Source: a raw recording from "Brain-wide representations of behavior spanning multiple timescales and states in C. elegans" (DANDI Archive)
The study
The authors image neurons across the head of freely crawling adult C. elegans while measuring locomotion and feeding, to ask how neurons represent behaviour, over which timescales, and how this depends on the animal's state. Some animals received a heat pulse; this one is a baseline animal with no stimulus.

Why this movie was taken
It is an unselected excerpt (volumes 103-202 of 1600) and may be uneventful. Young adult hermaphrodite, NeuroPAL strain SWF702. Spots are neuronal nuclei carrying GCaMP (brighter when calcium rises) and calcium-insensitive red proteins. Left: GCaMP as recorded, turning with the head, which the stage tracks. Top right: GCaMP centred and rotated to hold the head roughly still. Bottom right: red channel aligned alike; changes shared by both right panels are motion or focus. Spinning-disk volumes every 0.6 s, 100 frames, 0-59.54 s; 0.36 µm per pixel. Lightly smoothed maximum projection over depth, so nuclei at different depths overlap; fast movement smears them; alignment is rigid; bleaching is uncorrected; contrast is fixed. Neurons are not identified, and the picture may be rotated or mirrored. A separate camera scored reversals (backward crawling) at 0.0-3.6, 15.0-19.8, 27.7-36.7 and 43.3-46.3 s.

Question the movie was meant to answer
Does GCaMP brightness of individual head nuclei change over the minute, and is any change related in time to the direction of crawling?

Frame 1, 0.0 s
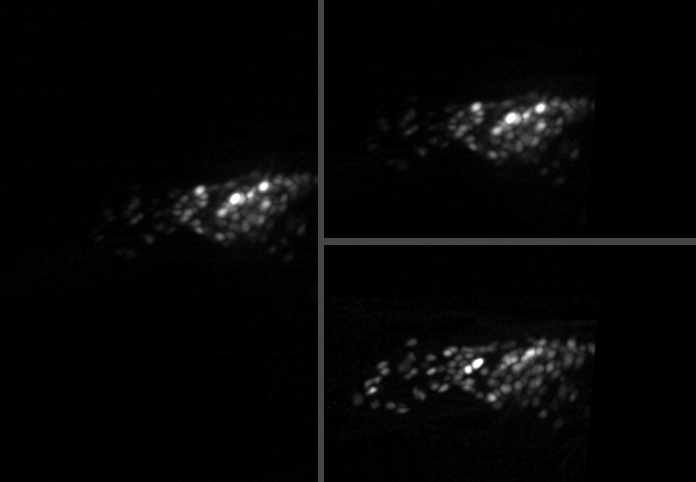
The system is the head nervous system of a crawling adult *C. elegans*, whose neurons sit in ganglia around the pharynx and wire together in the nerve ring. Sensory neurons feed interneurons, which bias command and motor neurons toward forward or backward crawling. Many worm neurons use graded potentials, so calcium entering through voltage-gated channels can rise and fall over seconds, and nuclear GCaMP reports it with some lag. In other recordings, AVA, AVE, RIM and AIB are active during reversals, while AVB, RIB and RID favour forward crawling. This recording asks whether individual neurons follow such switches without any applied stimulus.

The worm is now in a scored reversal, due to end at 3.6 s. Nuclei are sparse toward what is probably the nose and crowded in the ganglia behind; the nucleus-poor band between the two dense groups is probably the nerve ring. A few neurons, mostly in the posterior group, far outshine their neighbours in GCaMP, and they are not simply the brightest nuclei in the red channel, so total marker level alone does not explain the pattern. They could be reversal-active cells with high calcium, but strong GCaMP expression, high resting calcium or overlapping nuclei would look the same. Only their changes after the reversal ends can begin to separate these possibilities.

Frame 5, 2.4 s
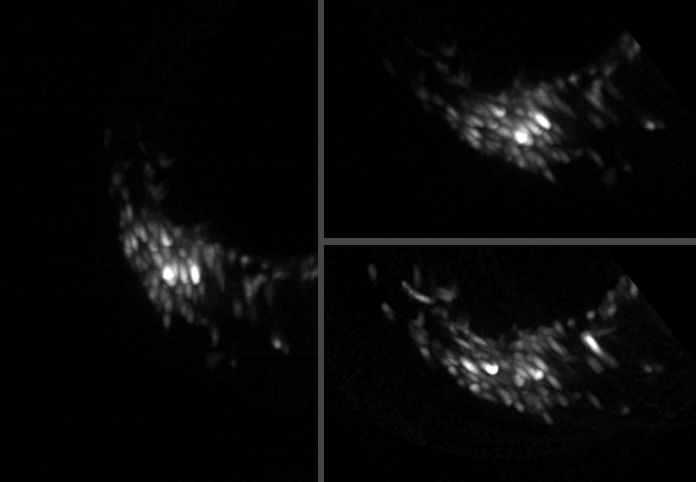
The worm bends its head and neck sharply while still in the scored reversal: the nearly straight head of 0.0 s swings around and is strongly curved by 1.8-2.4 s. Muscle on the inner side of the curve is presumably contracting while the opposite side relaxes. In other work, reversals often end in a steep, usually ventral, bend that reorients the animal, with head motor neurons such as SMD and RIV contributing. A row of nuclei trailing behind the ganglia along the inner side could be the retrovesicular ganglion and ventral cord, which would make this bend ventral, but that is a guess.

The same two posterior neurons remain the brightest in GCaMP throughout, so their calcium shows no clear fall before the reversal ends. The bright neuron near the nerve ring stands out until 1.8 s, then looks dimmer at 2.4 s; because nuclei smear in both channels then, this cannot be read as a calcium drop.

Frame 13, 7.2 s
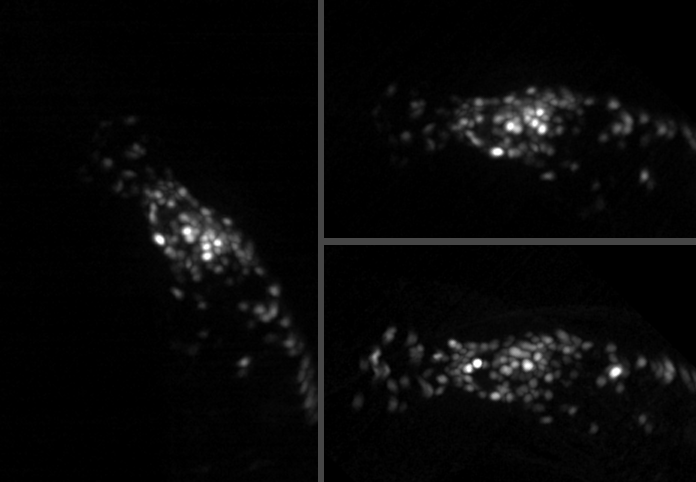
The worm switches from backward to forward crawling at about 3.6 s and unwinds its sharp bend: the head is still strongly curved at 4.2 s, nearly straight by 5.4 s, then gently curved the opposite way. The muscle that was shortened has probably relaxed while the other side takes over, as in a turn leading into a forward run.

Three neurons switch on as the run starts. One near the nerve ring, on the side opposite the trailing row of nuclei, brightens in GCaMP from about 5.4 s and has roughly tripled relative to its red counterpart by 6.6-7.2 s. Two adjoining posterior neurons brighten over the same seconds; these are not the pair that was bright in the reversal. If the row is ventral, the first cell is dorsal. RID, which has a dorsal soma and is active in forward crawling (PMC5120884), or RMED, active in dorsal head bends (PMC4854516), are guesses, and run and bend cannot yet be separated.

The reversal-bright posterior neurons stay near the top of the display range past the switch and only start to dim by about 7 s. AVA calcium is known to decay slowly after reversals (PMC8439659), so this does not exclude reversal-linked activity. An isolated far-side nucleus behind the ganglia is about four times its 0.0 s level, relative to red, at 5.4 s and already fading by 7.2 s.

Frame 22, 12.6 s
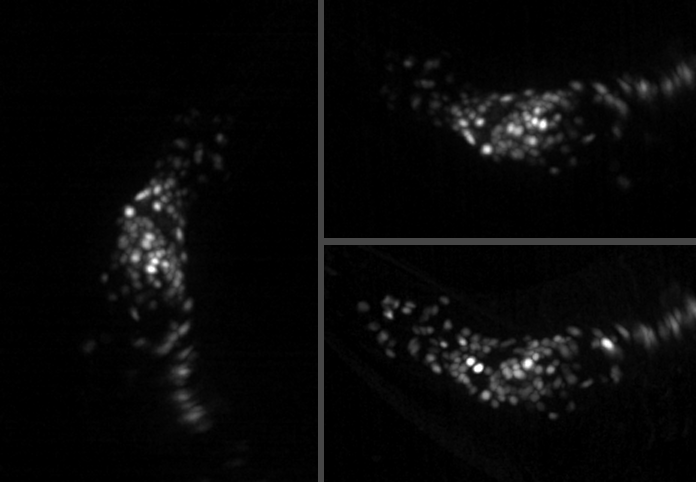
The worm is in its forward run, and its head swings from side to side as expected of crawling undulation. It bends toward the trailing row of nuclei at 8.4-9.0 s, straightens or bends slightly the other way at 9.6-10.8 s, then bends toward the row again, steeply by 12.6 s. The cycle of roughly 4 s probably reflects head and neck muscles on the two sides contracting alternately under head motor neuron drive.

The neuron near the nerve ring that brightened after the reversal stays among the brightest in GCaMP through both bend directions, easing only by 12.0-12.6 s. Calcium sustained across the swings fits the forward run better than a single bend phase, which modestly favours a forward-associated cell such as RID over RMED, still a guess.

The posterior group changes hands. The neuron just behind the nerve ring and its partner nearer the row, both brightest during the reversal, dim gradually, the first by roughly 30% by 12.6 s with steady red. The two adjoining neurons that lit up with the run now rank highest there. A slow fall after reversing fits reversal-active cells such as AVA, AVE or RIM better than a fixed high baseline, while the adjoining pair behaves as forward-active. An elongated nucleus just anterior to the far-side cell stands out at 12.6 s and looks brighter than early in the run.

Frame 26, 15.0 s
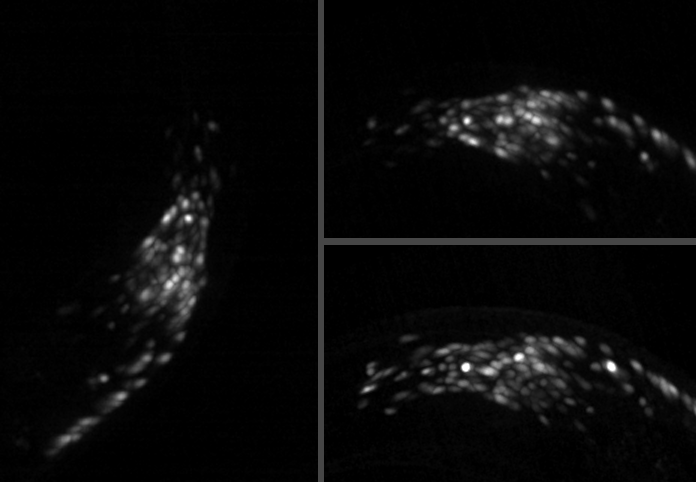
The worm swings its head and neck from one bend to the other and arrives at the start of the next scored reversal at 15.0 s. The side facing the trailing row of nuclei is concave until 13.8 s, the neck is nearly straight by 14.4 s, and the row lies along the convex side by 15.0 s. Muscle on the row's side has presumably relaxed while the opposite side shortens.

The far-side neuron near the nerve ring loses about a third of its mid-run GCaMP by 13.8-14.4 s while its red counterpart stays steady, so its calcium has probably begun to fall before the reversal. It is dimmer still at 15.0 s, although smear and weaker red make that last step uncertain. An early fall would suit a forward-associated cell whose activity wanes as the run ends.

The two adjoining posterior neurons that came on with the run remain brightest in their group to 14.4 s and blend into their neighbours at 15.0 s. The pair that was brightest in the first reversal is now near 60% of its starting level, with no rise at reversal onset. Command neurons such as AVA may already be depolarizing, with nuclear GCaMP lagging, but nothing here shows it.

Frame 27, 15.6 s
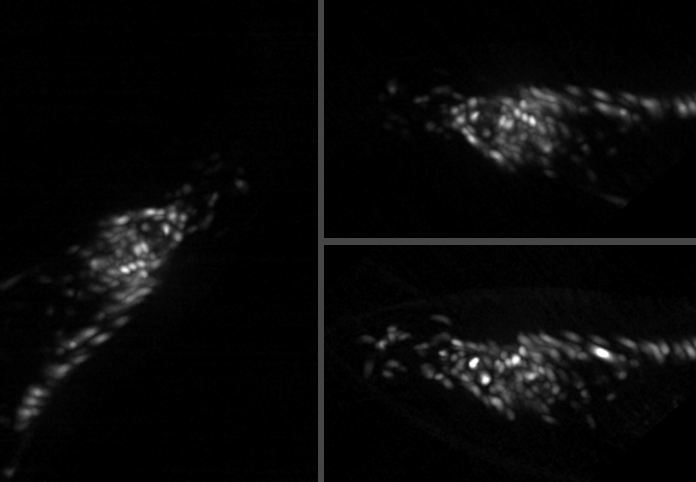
The worm begins its second scored reversal by straightening its neck quickly: the trailing row of nuclei, on the convex side at 15.0 s, is almost straight 0.6 s later, while farther back the body now curves toward the row. Muscle on the row's side is presumably shortening there. In reversing worms bends travel from tail to head, so a bend made in the forward run may be moving back toward the neck; one interval cannot show this. The row's nuclei look stacked across the body, but movement between depth slices can do that, so it says nothing about tissue compression.

GCaMP shows no clear reversal-linked rise. The neuron just behind the nerve ring, bright in the first reversal, is no brighter than at the end of the run. A short chain of posterior nuclei separates more distinctly, but the red pattern is rearranged too, so posture and depth may explain it. The far-side neuron of the forward run still does not dominate. Command neurons may already be active, with nuclear calcium yet to follow.

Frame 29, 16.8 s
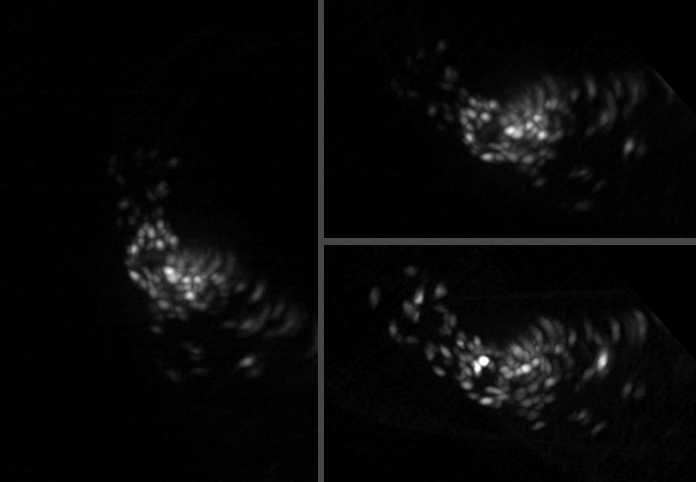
The worm bends its neck steeply toward the trailing row of nuclei as the reversal continues: the neck is almost straight at 15.6 s, clearly concave on the row's side at 16.2 s and sharply bent by 16.8 s. The earlier curvature lay farther back on the same side, so its appearance in the neck supports the tail-to-head bend travel expected of backward crawling, although stage tracking hides the body's own path. The spoke-like arcs of nuclei behind the ring appear in both channels and are movement during the scan.

The neuron just behind the nerve ring brightens in GCaMP by about a third between 15.6 and 16.8 s while its red counterpart is steady, the first sign of calcium rising with this reversal. Reversal-active cells such as AVA, AVE or RIM could do this after nuclear GCaMP's lag, but the steep bend is an alternative driver. Its partner nearer the row has not clearly followed. The two adjoining posterior neurons of the forward run have dropped well below their run level, and the far-side nerve-ring neuron keeps fading relative to red, consistent with low calcium during reversal.

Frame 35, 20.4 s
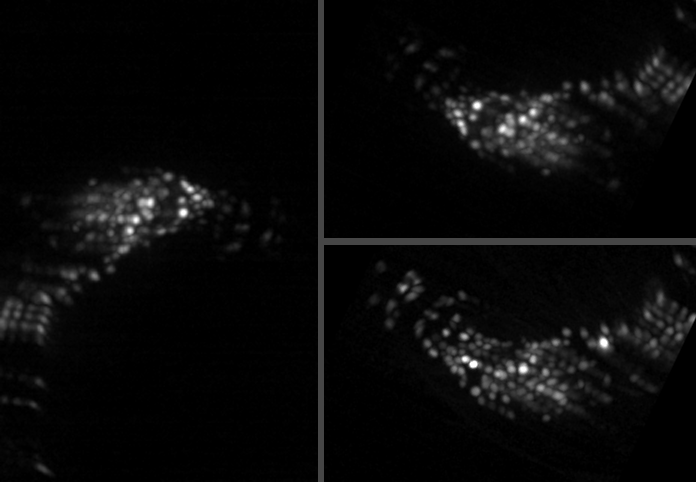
The worm ends its reversal with a deep turn and switches to forward crawling after 19.8 s. Its neck unbends by 17.4-18.0 s while the body behind curves away from the trailing row of nuclei; that curve nears the ganglia by 18.6 s, again fitting tail-to-head travel. The neck is nearly straight at 19.2 s, then bends steeply toward the row by 20.4 s, swinging the head around. The first reversal ended with a bend to this same side, which suits the ventral turns known after reversals but does not prove the side is ventral.

A neuron just anterior to the nerve ring, on the row's side, roughly doubles in GCaMP between 16.8 and 18.6 s and stays bright through 20.4 s, with steady, modest red. Its calcium rises before the turn. RMEV, a ventral cell active in ventral head bends (PMC4854516), is only a guess, since the rise comes while the neck is unbending.

The neuron just behind the ring and its partner nearer the row peak at 17.4-19.2 s and outlast the switch, as slowly decaying reversal-active cells would. They do not reach the level of the first reversal. The far-side neuron near the ring is meanwhile at less than half of its mid-run GCaMP relative to red.

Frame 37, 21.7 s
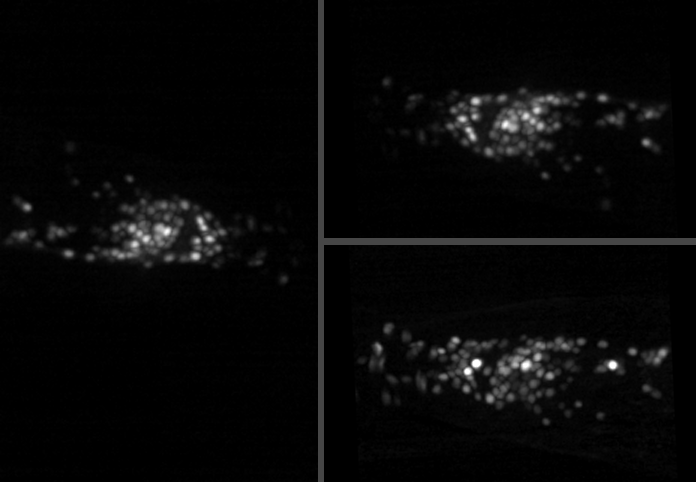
The worm relaxes its post-reversal turn within about 1.2 s as it starts its forward run: the deep bend toward the trailing row of nuclei at 20.4 s is shallow by 21.0 s and nearly gone by 21.7 s. Muscle on the row's side has presumably relaxed as drive shifts to the opposite side, much as after the first reversal.

The row-side neuron just anterior to the nerve ring is still bright in GCaMP as the neck straightens, but is about a quarter dimmer at 21.7 s than at 20.4 s, with little change in red. Its calcium signal therefore outlasts the bend and is probably starting to fall, although slow GCaMP decay could do this in a bend-driven cell such as RMEV.

Across the head, on the far side of the ring, an elongated signal stands out throughout; at 21.7 s it looks like two adjoining nuclei. The neuron that brightened about 2 s after the first reversal is still dim, so a repeat of that forward-run rise remains untested. The neuron just behind the ring keeps its reversal brightness 1-2 s into the run, again showing no sharp switch at the change of direction; a slow fall would not yet be visible.

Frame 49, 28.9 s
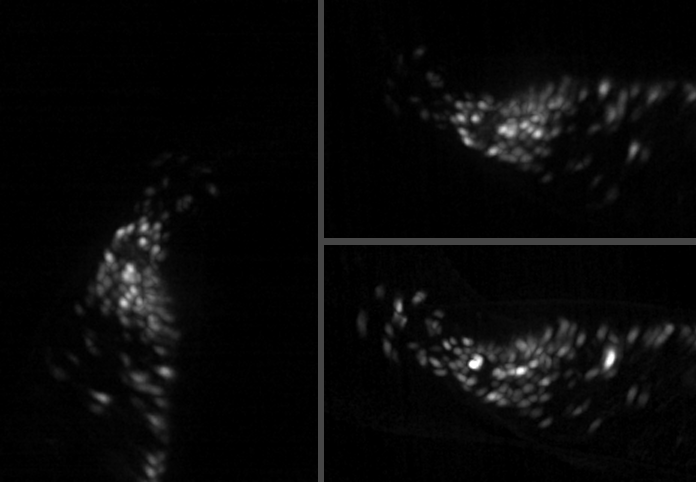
The worm crawls forward with a swinging head and neck, then enters its third scored reversal at 27.7 s. The side carrying the trailing row of nuclei is convex behind the ganglia at 22.9-24.1 s, concave at 25.3 s, convex again at 27.7 s, then concave at 28.9 s. Muscles on the two sides are presumably still alternating, and the reversal again begins with a neck bend toward the row.

The row-side neuron that lit up around the turn falls back to about a third of its peak GCaMP in the run, fitting a turn-linked or reversal-linked cell better than a forward-run one. The far-side neuron near the ring rises again, its GCaMP relative to red climbing by roughly half by 25.3-27.1 s: a weaker repeat of the first run.

The posterior neurons split. The two adjoining neurons that were bright in the first run peak again at 25.3-26.5 s and dim once the reversal begins, so they behave as forward-active. The neuron just behind the ring and its partner nearer the row do the opposite, sinking to their lowest so far by about 27-28 s. The first of these is slightly brighter by 28.9 s, 1.2 s into the reversal, a possible start of a command-neuron-like rise, though smear limits this.

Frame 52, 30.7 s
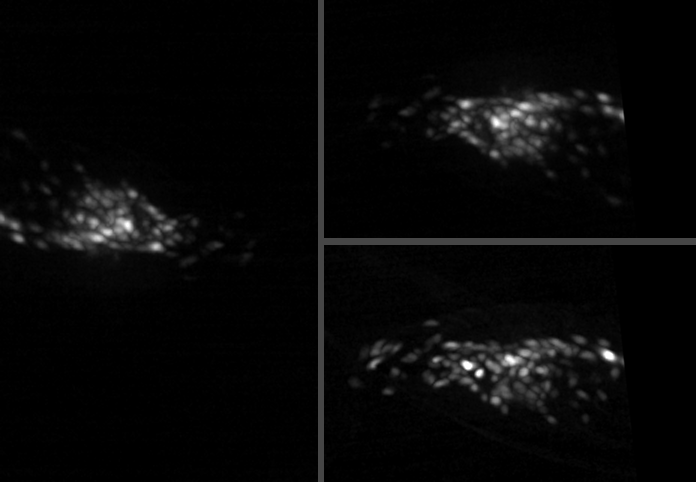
The worm carries a body bend forward into its neck as it backs up. While the ganglia are nearly straight at 29.5 s, the body behind already curves away from the trailing row of nuclei. By 30.1 s that curve includes the ganglia, with the row on its convex side, and by 30.7 s the neck is nearly straight again. This repeats the tail-to-head travel of the second reversal and fits body-wall muscle opposite the row shortening progressively forward.

On the row's side, a neuron at the anterior edge of the nerve ring becomes one of the brightest in GCaMP by 30.7 s, nearly doubling since 29.5 s with only a moderate red counterpart. It is probably the cell that lit up about 3 s into the previous reversal, so its calcium may rise again at a similar delay. Because this reversal continues to 36.7 s, later frames can help separate reversal-linked from turn-linked activity. The neuron just behind the ring also continues to brighten, already above its level at reversal onset by 29.5 s while nuclei are sharp; smear makes its further gain at 30.1-30.7 s less certain.

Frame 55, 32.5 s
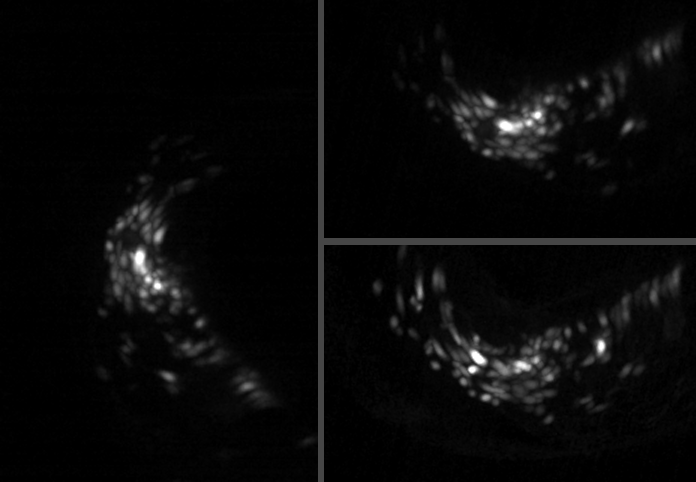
The worm, still backing up, swings from a nearly straight neck into a deep bend toward the trailing row of nuclei. The nose tips that way first at 31.3 s, the body behind the ganglia is concave on the row's side by 31.9 s, and by 32.5 s the whole head and neck form a C. Muscle on the row's side is presumably shortening while the opposite side relaxes. Because the reversal lasts until 36.7 s, such deep bends are not confined to the turn that ends it.

The neuron just behind the nerve ring and its partner nearer the row dominate GCaMP at 32.5 s, back near the top of the display range as in the first reversal. Both are well over their levels at this reversal's onset while their red counterparts are steady, so calcium has very probably risen. At 31.3 s, before the deep bend, the pair is already elevated, which favours the reversal over the bend as the driver. The two adjoining posterior neurons of the forward runs and the far-side neuron near the ring are now dim.

The row-side neuron at the ring's anterior edge remains visible but no longer ranks among the brightest; it was already bright before this bend, so the bend did not trigger it.

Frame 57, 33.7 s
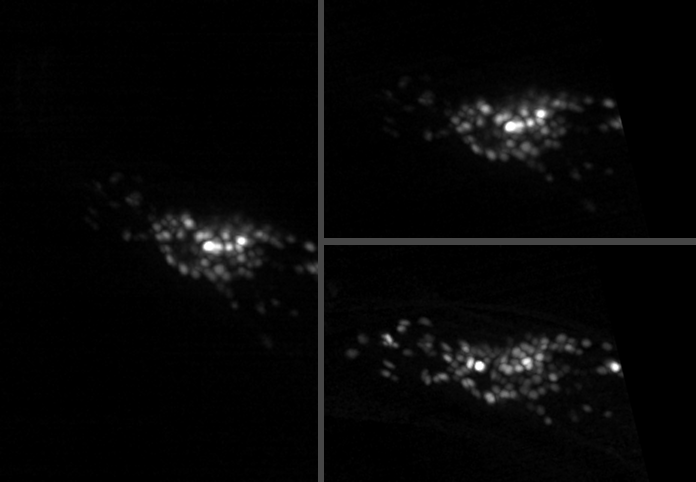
The worm unwinds its deep neck bend within about 1.2 s while still backing up. By 33.1 s the body behind the ganglia is nearly straight but the nose still tips toward the trailing row of nuclei; by 33.7 s the nose has come into line too. Relaxation thus reaches the nose last, as expected if the bend leaves tail to head during backward crawling, with muscle on the row's side presumably lengthening in that order.

The neuron just behind the nerve ring and its partner nearer the row stay brightest in GCaMP as the bend disappears, at or near the top of the display range. At 33.7 s the nuclei are round and sharp, and the brightest red nucleus, farther forward, has no matching GCaMP peak. The deep bend is therefore not needed to keep the pair bright. A fixed high baseline is unlikely, because the same pair faded during both earlier forward runs; sustained reversal calcium is the better reading.

The row-side neuron at the ring's anterior edge stays moderately bright, with no clear new rise.

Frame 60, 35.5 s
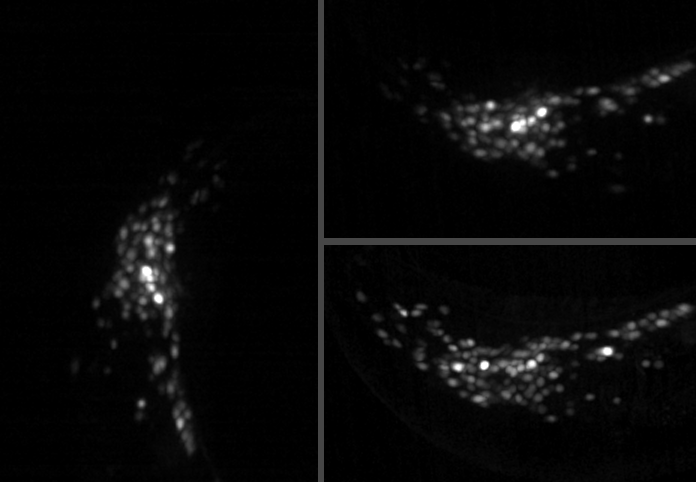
The worm carries another full bend through its neck while backing up. The body behind the ganglia curves away from the trailing row of nuclei at 34.3 s, sweeping fast enough to smear there. The neck is straight by 34.9 s and concave on the row's side by 35.5 s. Similar opposite curvature came at 30.1 s, so reverse undulation cycles in roughly 4 s, presumably as body-wall muscles alternate.

The row now extends far behind the ganglia as a line of nuclei. Because the dorsal cord lacks neuronal cell bodies, this strengthens the guess that it is the retrovesicular ganglion and ventral cord, making bends toward it ventral.

The two reversal-linked posterior neurons stay at the top of the GCaMP display range through both bend directions, so bend phase does not set their brightness; calcium sustained by the backward state fits best. The far-side neuron near the ring stays dim, at about a third of its first-run GCaMP relative to red. The row-side neuron at the ring's anterior edge is more prominent at 34.3-34.9 s, with a moderate red counterpart, then slightly weaker at 35.5 s: at most a small calcium rise, still before the scored end.

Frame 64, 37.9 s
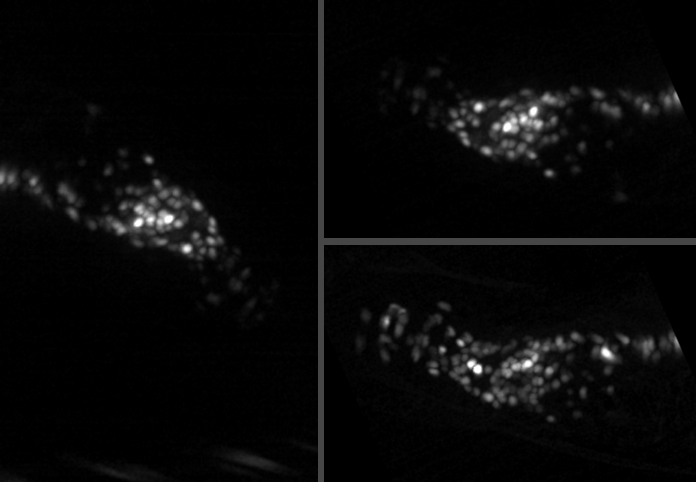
The worm ends its third reversal with a steep turn and switches to forward crawling after 36.7 s. The neck stays concave on the side of the trailing row through 36.7 s, then the head swings toward that side by roughly 100° within 1.2 s while the row behind it smears. By 37.9 s the neck is nearly straight, with the nose still tipped that way. All three reversals so far have ended with a bend to this side, as expected if it is ventral. Smeared spots arriving across from the head at 37.9 s are probably nuclei in the worm's own body, suggesting an omega-like loop.

The row-side neuron at the ring's anterior edge becomes more prominent in GCaMP at 37.3-37.9 s, without a matching red peak. It was also bright around the previous turn, so turn-linked calcium is better supported, although it had brightened earlier in this reversal too. An isolated far-side nucleus behind the ganglia nearly doubles in GCaMP between 36.1 and 37.9 s with unchanged red, as it had brightened around the end of the first reversal.

The two reversal-linked posterior neurons hold near the top of the display range, with no fall at the switch. The far-side neuron near the ring starts to brighten at 37.3-37.9 s.

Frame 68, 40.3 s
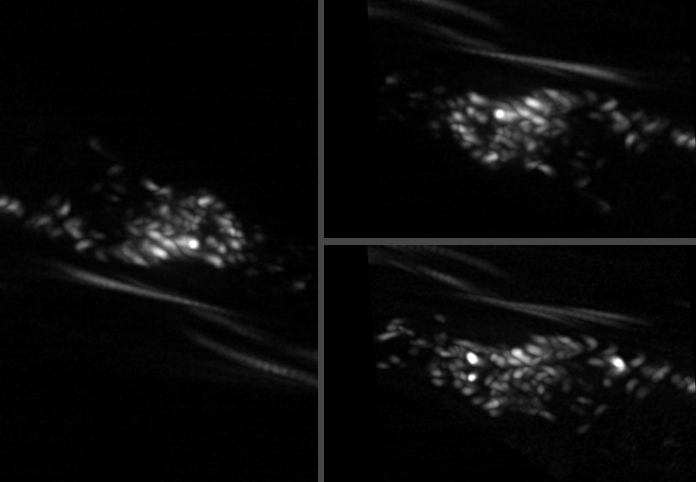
The worm swings out of its post-reversal turn and begins its forward run beside its own folded body. A single file of spaced nuclei, visible in both channels, lies across from the head on the trailing row's side at 38.5-39.1 s. These are probably its own ventral cord motor neurons, which supports an omega-like turn. By 40.3 s they are long streaks close to the head, as the two body parts presumably slide past each other. The neck straightens by 38.5 s and the nose tips back toward the row at 39.7 s, so head muscles keep alternating.

The row-side neuron at the ring's anterior edge dims by about a third between 38.5 and 39.7-40.3 s. Falling calcium after the turn fits turn-linked or reversal-linked activity, though body roll could contribute. The isolated far-side nucleus behind the ganglia stays bright, peaking near 39.7 s.

The two reversal-linked posterior neurons remain near the top of the display range to 39.1 s, about 2.4 s into the run; by 40.3 s the one nearer the row is dimmer. Slow decay like that reported for AVA (PMC8439659) would explain the delay. The far-side neuron near the ring is moderately bright at 40.3 s, above its reversal level relative to red, so its forward-run rise is probably beginning again.

